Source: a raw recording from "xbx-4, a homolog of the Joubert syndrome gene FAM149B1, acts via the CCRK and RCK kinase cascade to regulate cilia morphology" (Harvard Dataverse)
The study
XBX-4 is the worm homolog of the Joubert syndrome protein FAM149B1. The authors filmed GFP-tagged XBX-4 in sensory cilia of live wild-type worms and dyf-18 mutants; DYF-18 is the worm CCRK kinase. The deposit covers AWA, amphid and phasmid cilia, with kymographs and particle velocity measurements.

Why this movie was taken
It is one of many recordings collected for kymographs of the tagged protein in cilia. The deposit includes recordings used for kymographs and others set aside; which group this one belongs to is not stated here, so particle movement should not be assumed. It shows the head of a dyf-18 mutant, imaged at the amphid cilia. Grey is GFP::XBX-4, expressed from the xbx-4 promoter (promoter and tag order inferred from the file name). Dendrites and tissue autofluorescence may also appear. One channel, single plane, full field 512 x 512 px at 0.133 µm per pixel; 239 frames about 0.301 s apart, 0 to 71.6 s. No stimulus is recorded; age, immobilisation and orientation are unknown. Light smoothing and fixed contrast with gamma 0.5; bright spots may clip. No bleach, drift or focus correction was applied for this version.

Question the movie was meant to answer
Where is GFP::XBX-4 in amphid cilia lacking normal DYF-18, and does any of it move along them, and if so how fast?

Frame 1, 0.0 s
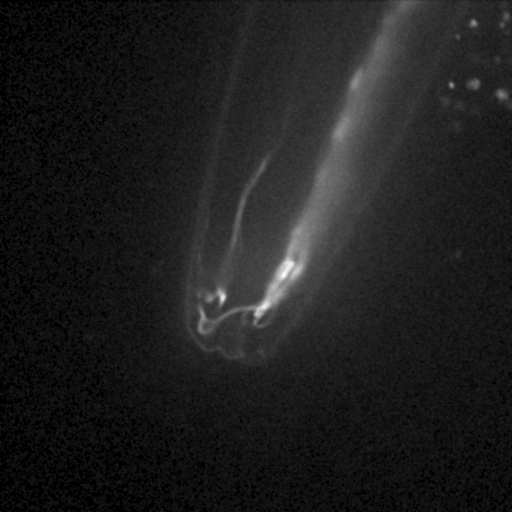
The frame shows the nose of a worm where amphid sensory neurons send dendrites forward, ending in cilia bundled toward a pore in the cuticle. In wild-type amphid channel cilia, intraflagellar transport (IFT) carries cargo outward, with kinesin-II and OSM-3 together along the middle segment and OSM-3 alone beyond it. Dynein returns it, all at roughly 1 µm/s. DYF-18 is a CCRK-family kinase that acts with the MAK-like kinase DYF-5 to restrain cilium length (PMC9391949), probably in part through IFT. The movie asks where XBX-4 resides without normal DYF-18, and whether it rides along the cilia.

GFP::XBX-4 is present in this mutant's sensory endings. It fills the amphid dendrite bundle diffusely and is concentrated over a stretch about 9 µm long that stops some 6 µm short of the nose margin. It is brightest in short parallel rods at the proximal end of that stretch and nearly as bright at its narrow distal end. The rods are probably ciliary bases or proximal cilia, and the distal brightness may be where several cilia converge, though overlapping neurons prevent assigning individual segments. A thinner, fainter process with a bright ending near the tip is probably another head sensory neuron. The curved strand crossing the nose joins the distal end of the amphid stretch; it could be a misrouted or elongated cilium, a wing-neuron cilium, or cuticle-associated signal. XBX-4 therefore does not need normal DYF-18 to reach this region, but one frame cannot distinguish transported from stationary protein.

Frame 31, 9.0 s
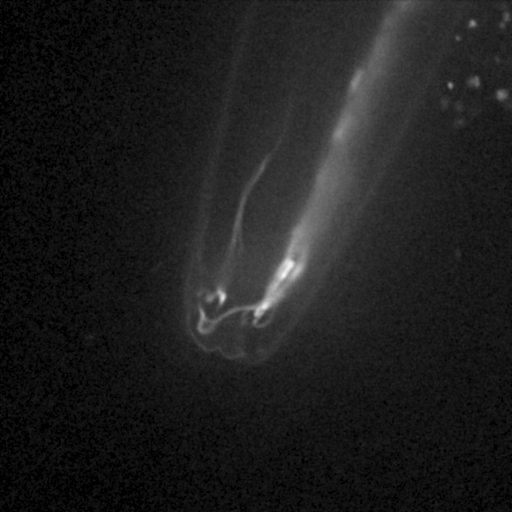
The mutant's sensory endings hold their XBX-4 distribution steady over these 9 seconds: the paired bright rods, the narrowing stretch beyond them and the strand crossing the nose keep their places and nearly their relative brightness. A particle carried at about 1 µm/s could travel most of a cilium in this time, so an unchanged pattern does not rule out transport. It fits either a largely anchored pool, probably at ciliary bases or proximal segments, or balanced delivery and return. No spot can be followed, and the bright rods would hide dim moving particles, so there is no speed to report.

The thin process beside the amphid bundle can be traced faintly several micrometres back from the nose and shows a faint fork nearer the tip, which supports its being a neuronal dendrite. Its middle stretch loses about 15% of its contrast while the strand does not dim. A slow, slight focus change is likelier than XBX-4 leaving the dendrite.

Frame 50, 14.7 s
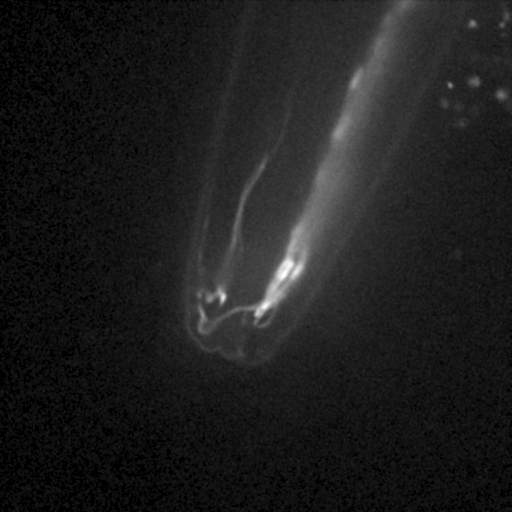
The mutant's sensory endings still hold XBX-4 in the same places, so most of the visible protein is either retained or replaced as fast as it leaves. The strand crossing the nose is the clearest test, because most of it lies apart from the crowded amphid bundle. Cargo carried at about 1 µm/s would cover more than half its roughly 9 µm length in this interval, yet no spot can be followed along it. If the strand is a cilium, this argues against frequent, bright XBX-4 trains there, but dim or closely spaced ones could be missed. There is still no speed to report.

The head shifts abruptly to a slightly different focal depth between about 10.2 and 10.8 s. The second of the paired amphid rods gains roughly 70% in contrast, the thin dendrite and the faint line on the opposite side of the nose sharpen, and the strand loses about a fifth of its contrast, all within half a second. Delivery of XBX-4 could not change separate endings together that fast. The small loop at the bundle's distal end persists; it is possibly a bent or curled cilium, consistent with impaired length control but not proof of it.

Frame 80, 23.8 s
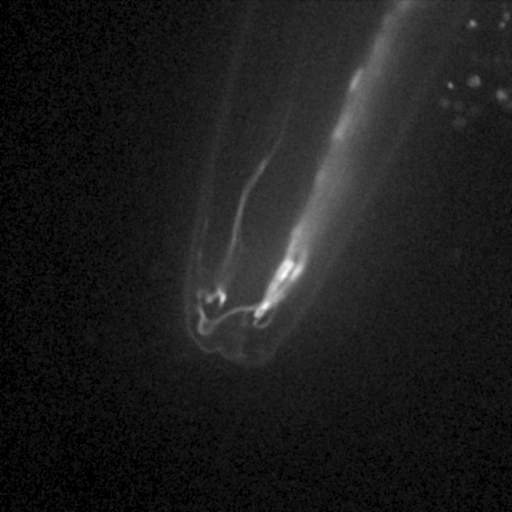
The mutant's sensory endings keep XBX-4 where it was: the paired amphid rods, the bright clumps opposite them and the small distal loop hold their positions for another 9 seconds. Two bright patches farther back along the dendrite bundle also stay put, so they are unlikely to be cargo moving toward the cilia. They are probably local swellings or overlapping dendrites.

The strand crossing the nose stays fairly smooth, with no discrete travelling spot to follow. Its far end bends into a fixed hook below the opposite clumps, which favours a neuronal process, possibly a misplaced cilium, over a cuticle fold. XBX-4 could be spread along it by diffusion or binding, while weak or closely spaced transport would go unseen here. The thin dendrite and the second rod dim by about 5 to 10%, while the haze inside the head falls by about 2%. Slow bleaching with perhaps a trace of focus drift explains this better than protein loss.

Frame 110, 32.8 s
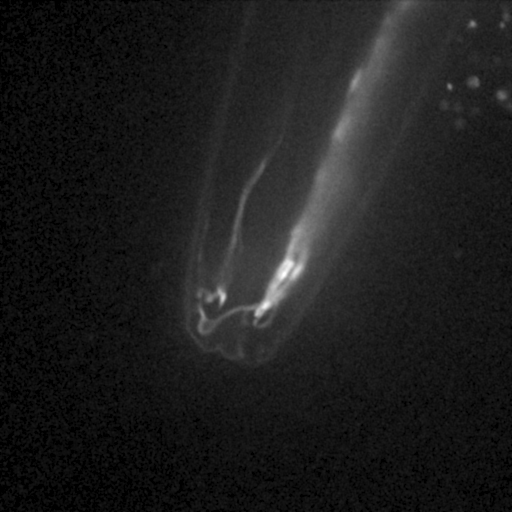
The mutant's sensory endings again keep XBX-4 in place, so the steady pattern now spans over 30 seconds. That is longer than a roughly 1 µm/s particle would need to cross this ciliary region. The paired amphid rods, the clumps opposite and the hooked strand neither fill nor empty, and no discrete spot can be followed along the strand. A retained pool, probably bound at ciliary bases or membranes, is the simplest reading, but balanced exchange or weak transport could look the same, so there is still no speed to report.

The loop at the bundle's distal end is a nearly closed ring about 2 µm across with a dark centre, and its rim is no brighter or more complete than 9 seconds ago. A curled cilium, two crossing cilia or a swollen tip seen in outline could each produce it. Its stability shows no ciliary growth or XBX-4 redistribution over this time.

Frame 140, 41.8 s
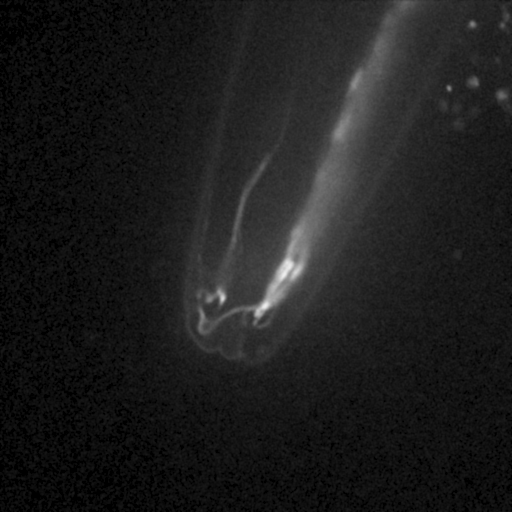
The mutant's sensory endings still retain XBX-4 where it was, now for more than 40 seconds. The paired amphid rods and the opposite clumps keep their positions, and no discrete spot travels along the strand crossing the nose. Even a slowed particle at about 0.25 µm/s could have covered the strand's roughly 9 µm in the time so far. Frequent, bright carriers are therefore unlikely there, but dim or closely spaced ones could still escape notice, and the crowded rods are a weaker test. Stable binding or balanced exchange both still fit.

The second rod and the distal ring lose contrast slowly, by roughly 15 and 25%, while the strand and the thin dendrite hardly change. The haze inside the head has fallen about 9% since the start, so bleaching accounts for part of this dimming; a gradual drift in focal depth probably accounts for the rest, because bleaching alone should affect all the endings alike. Nothing gains the signal these two structures lose, so XBX-4 does not appear to be moving between them.

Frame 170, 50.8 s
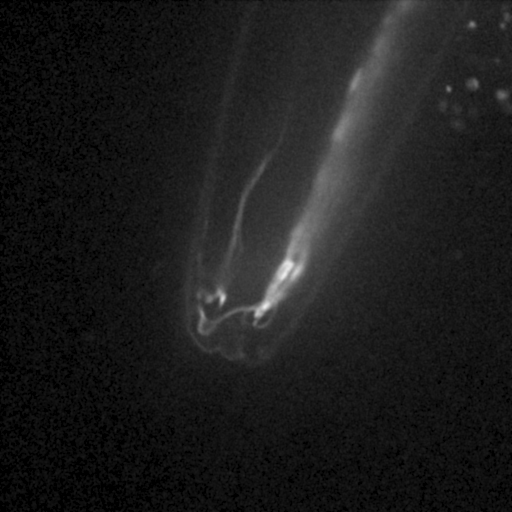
XBX-4 stays where it was in the mutant's sensory endings: over another 9 seconds the paired amphid rods, the opposite clumps and the hooked strand do not move, and their brightness changes only by slow dimming. The strand remains smooth, with no spot advancing along it. Retention, or exchange too even or dim to see, still explains this best, and there is no speed to report.

The ring at the bundle's distal end, the thin dendrite's side fork and the nose outline look as they did 9 seconds earlier, so the endings show no growth or branching. A misrouted or curled cilium is not the only reading of the strand and ring. In wild-type worms, AWC cilia spread as flattened fans and AWB carries two irregular cilia (PMC6624019), so the edge of a wing cilium could look like this. Their shapes alone do not show a *dyf-18* defect.

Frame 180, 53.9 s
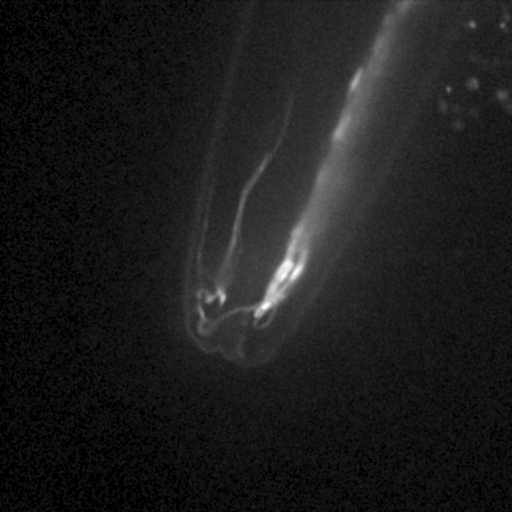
The mutant's sensory endings keep XBX-4 in the same compartments, and the changes over these 3 seconds are better explained by the head shifting through focus than by transport. Between about 53.0 and 53.9 s, the second amphid rod nearly doubles in contrast and the rear stretch of the thin dendrite and the line on the opposite side of the nose sharpen, while the strand crossing the nose and its hook lose about 30%. These structures lie up to about 30 µm apart, too far for cargo at about 1 µm/s to link them so quickly. No spot advances along any of them, so there is still no speed to report.

At this depth the amphid rods separate more clearly, supporting XBX-4 enrichment in several neighbouring endings, probably at their ciliary bases. The opposite line now runs almost to the clumps, so it may be a dendrite supplying them, though a cuticle edge remains possible. The thin dendrite's side fork keeps its brightness as the main shaft sharpens beside it, so it may be a separate process at another depth, not a branch.

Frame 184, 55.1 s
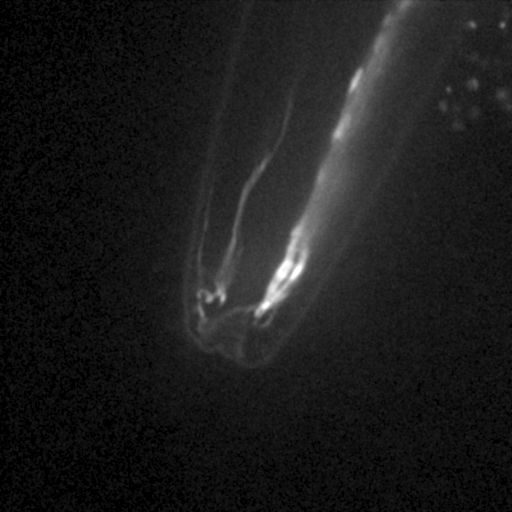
The mutant's sensory endings keep their XBX-4 in place, and the head shifts further through focus after a brief pause. Little changes until about 54.5 s; from then the strand crossing the nose and its hook dim along most of their length, while the paired amphid rods and the rear of the thin dendrite sharpen. Transport at about 1 µm/s would carry protein only about 0.6 µm in that time, and even free diffusion would probably need several seconds to drain a roughly 9 µm process, so real XBX-4 loss is unlikely.

The thin dendrite's side fork stays about as bright as before while the main shaft keeps brightening, so it stands out less without fading. That is consistent with a separate process at another depth. A small twitch of head or pharyngeal muscle could cause such quick shifts, though stage movement is equally possible. The patches along the dendrite bundle stay fixed and no spot travels, so there is still no speed to report.

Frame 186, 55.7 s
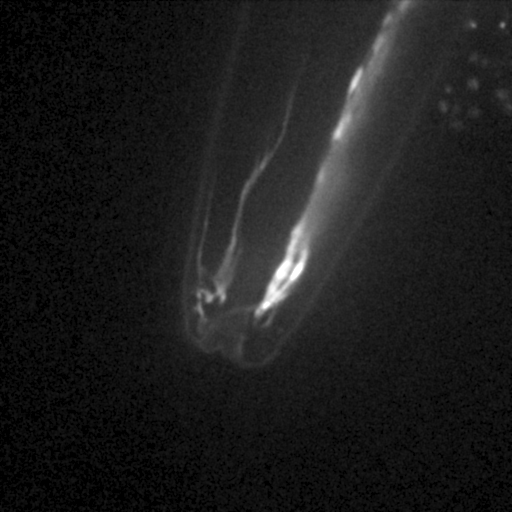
The mutant's sensory endings keep XBX-4 in place while the head continues the same slight shift through focus. The strand crossing the nose fades further, losing about another third of its contrast, as the thin dendrite becomes traceable farther back from the nose. The distal ring behaves both ways: its far rim is now brighter than before the shift while its side next to the strand fades, so its two sides probably lie at different depths. This continuous change across separate structures in 0.6 s again argues against protein leaving one and entering another. No spot advances, so there is still no speed to report.

The new depth clarifies the anatomy. The line on the opposite side of the nose now separates from the outer cuticle edge and bends into the clumps, making a dendrite more likely than the cuticle edge considered earlier. The thin dendrite broadens as it reaches the same cluster, so the clumps are probably XBX-4-rich ciliary endings of at least two neurons, whose identities remain unknown. A short spur at the thin dendrite's bend hints that a second process runs alongside it there.

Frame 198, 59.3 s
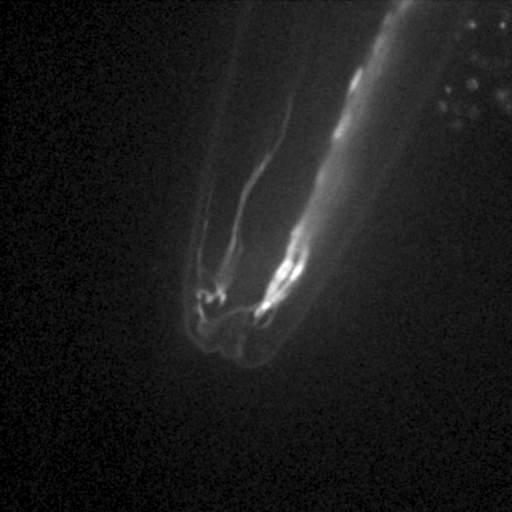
The mutant's sensory endings keep XBX-4 in place. The head holds the new focal depth until about 58.7 s, then moves part of the way back within roughly 0.6 s. The strand crossing the nose regains only a small part of its contrast, staying well under half of what it had at 50.8 s, and its hook remains blurred, while the amphid rods, the rear of the thin dendrite and the opposite line dim slightly. The strand changes along its length without a bright front entering from either end, so refilling by transport is unlikely. Its partial return in step with the other structures' dimming also argues against bleaching or real XBX-4 loss as the main cause of the earlier fade.

The head settles at a new depth, so a brief muscle twitch that fully relaxes explains the event poorly; a lasting change of head posture or stage position fits better. The thin dendrite's broad ending shows a fainter second edge beside the main shaft. That could be a neighbouring process converging on the same cluster, or the outline of a swollen dendrite tip. The opposite line looks slightly beaded, but no bead can be followed, so there is still no speed to report.

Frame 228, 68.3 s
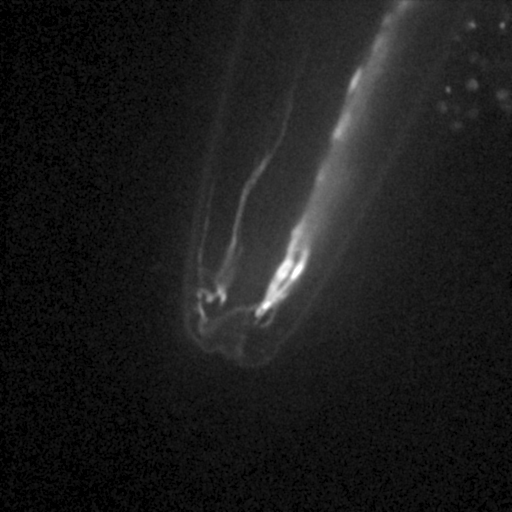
The mutant's sensory endings keep XBX-4 in place for another 9 seconds. The paired amphid rods, the opposite clumps and the two patches along the dendrite bundle do not move, and their brightness varies by no more than about 10%. The head stays near the intermediate focal depth it reached at 59.3 s: the crossing strand remains faint, and the rear of the thin dendrite is no easier to trace than at the start of this interval.

The amphid signal ends about 6 µm short of the nose margin. XBX-4 probably enters at least the proximal cilia. The enriched stretch is about 9 µm long, close to the roughly 8 µm reported for phasmid cilia (PMC11043347), so it could also include much of the ciliary length; distal segments may instead hold too little to see, lie at another depth or be short. Without a ciliary-base marker, these remain indistinguishable. The steady pattern suggests retention or balanced exchange; no carrier can be followed, so there is no speed to report and slow or weak transport remains possible.

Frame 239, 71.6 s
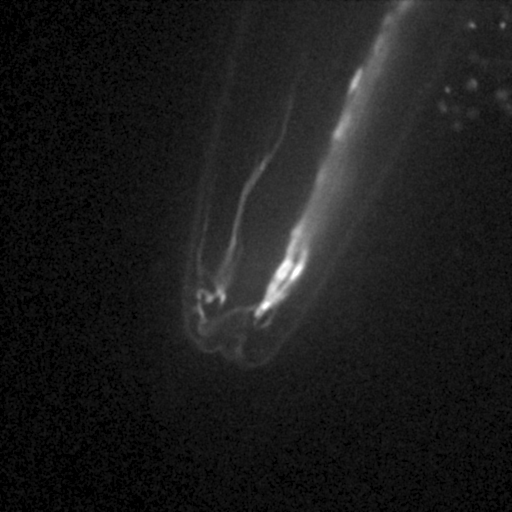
The mutant's sensory endings keep XBX-4 where it was through the end of the recording. In these last 3 seconds, about 3 µm of travel for cargo at 1 µm/s, the amphid rods, the opposite clumps and the two dendrite patches stay fixed, and no spot can be followed. The second rod dims by about 5% with no matching gain elsewhere.

The nose margin has a notch between two lobes with a faint line running inward, probably the lips around the mouth opening, present throughout the recording. These surface folds are about as bright as the strand only now that the strand is out of focus. In the first 10 seconds the strand was about five times stronger than the inward line, and it joins the XBX-4-rich distal end of the amphid stretch. A neuronal process is therefore likelier than a cuticle fold, although the strand's identity is still unproven.

Over 72 seconds, XBX-4 remains concentrated in the dendrite endings and probably the proximal cilia without normal DYF-18. Retention explains this most simply, but balanced exchange or dim transport remains possible, and no speed can be measured.

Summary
Amphid neurons extend dendrites to the nose, where they end in cilia. IFT motors build and maintain these cilia, and other work shows that DYF-18 acts through DYF-5 to restrain their length (PMC9391949). In this *dyf-18* mutant, GFP::XBX-4 fills the amphid dendrite bundle diffusely. It is concentrated over a stretch of about 9 µm that ends some 6 µm short of the nose margin, most strongly in paired rods that are probably ciliary bases or proximal cilia, and again at the narrow distal end. Clumps opposite, reached by one or more thin processes, are probably other sensory endings.

This distribution persisted from 0 to 71.6 s. The rods, the clumps and two patches along the bundle did not move. The haze inside the head fell by about 17%, as bleaching would produce. Three abrupt, coordinated changes fit head motion through focus, not transport: a small one at 10.2–10.8 s; a larger one in two steps from 53.0 to 55.7 s, when the crossing strand lost about 70% of its contrast as the rods and thin dendrite sharpened; and a partial return at 58.7–59.3 s. The strand then stayed faint to the end. XBX-4 is probably retained, although balanced exchange would look the same.

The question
The movie answers this partly. It shows where XBX-4 is: in the dendrites, enriched in the amphid endings and probably the proximal cilia (0.0 s, and most clearly 55.7–58.7 s). Normal DYF-18 is therefore not strictly required for it to reach this region. Without a ciliary-base marker, base and cilium cannot be separated, and distal segments may be dim, short or out of focus. Amounts cannot be compared with wild type, because brightness scaling and head orientation differ between recordings.

No movement along these endings could be measured, so no speed can be given. Between 12 and 53 s, steady streams of particles moving outward at 0.25 or 0.8 µm/s, one every 3 to 9 s, should have been detectable along the strand, the thin dendrite and the rods if each added about 10% to the local signal; none was found in either direction. Dimmer, rarer or closely spaced carriers remain possible, and the rods flicker enough to hide weak ones. Two wild-type recordings gave no clear XBX-4 tracks either: slow rearward streaks in one match the speed at which its frames were shifted during alignment. The lack of movement here is therefore not evidence that losing DYF-18 stops XBX-4 transport.

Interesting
1. Two elongated patches in the dendrite bundle stay fixed, roughly 20 and 26 µm behind the rods (0.0–71.6 s). They could be local XBX-4 retention, swellings or overlapping dendrites. I am confident that they are stationary, but not of the cause. A cytosolic or membrane marker in single neurons would distinguish these.

2. Each amphid rod resolves as a discrete bright compartment at 55.7 s, with weaker signal just beyond and a second bright point at the distal end of the stretch. XBX-4 may bind near the transition zone or middle segment, while the distal point may be cilia converging on the pore; greater thickness or overlap could explain both. My confidence is moderate, and the rods clip at this time. Co-imaging a transition-zone protein and an IFT protein would place it, and FRAP would separate binding from exchange.

3. The crossing strand joins the distal end of the amphid stretch and, in focus, is about five times stronger than the inward surface line at the lips, so it is probably neuronal; the ring beside it is less certain. They could be wing-neuron cilia or misplaced cilia. Curved or looped processes also appear near the nose in three other *dyf-18* recordings, while endings in two wild-type recordings look straighter, one with a Y-shaped process. That is suggestive only, because few worms were compared and their orientations differ. Z-stacks with AWB or AWC markers, plus *dyf-18* rescue, would identify them and show whether the mutation matters.

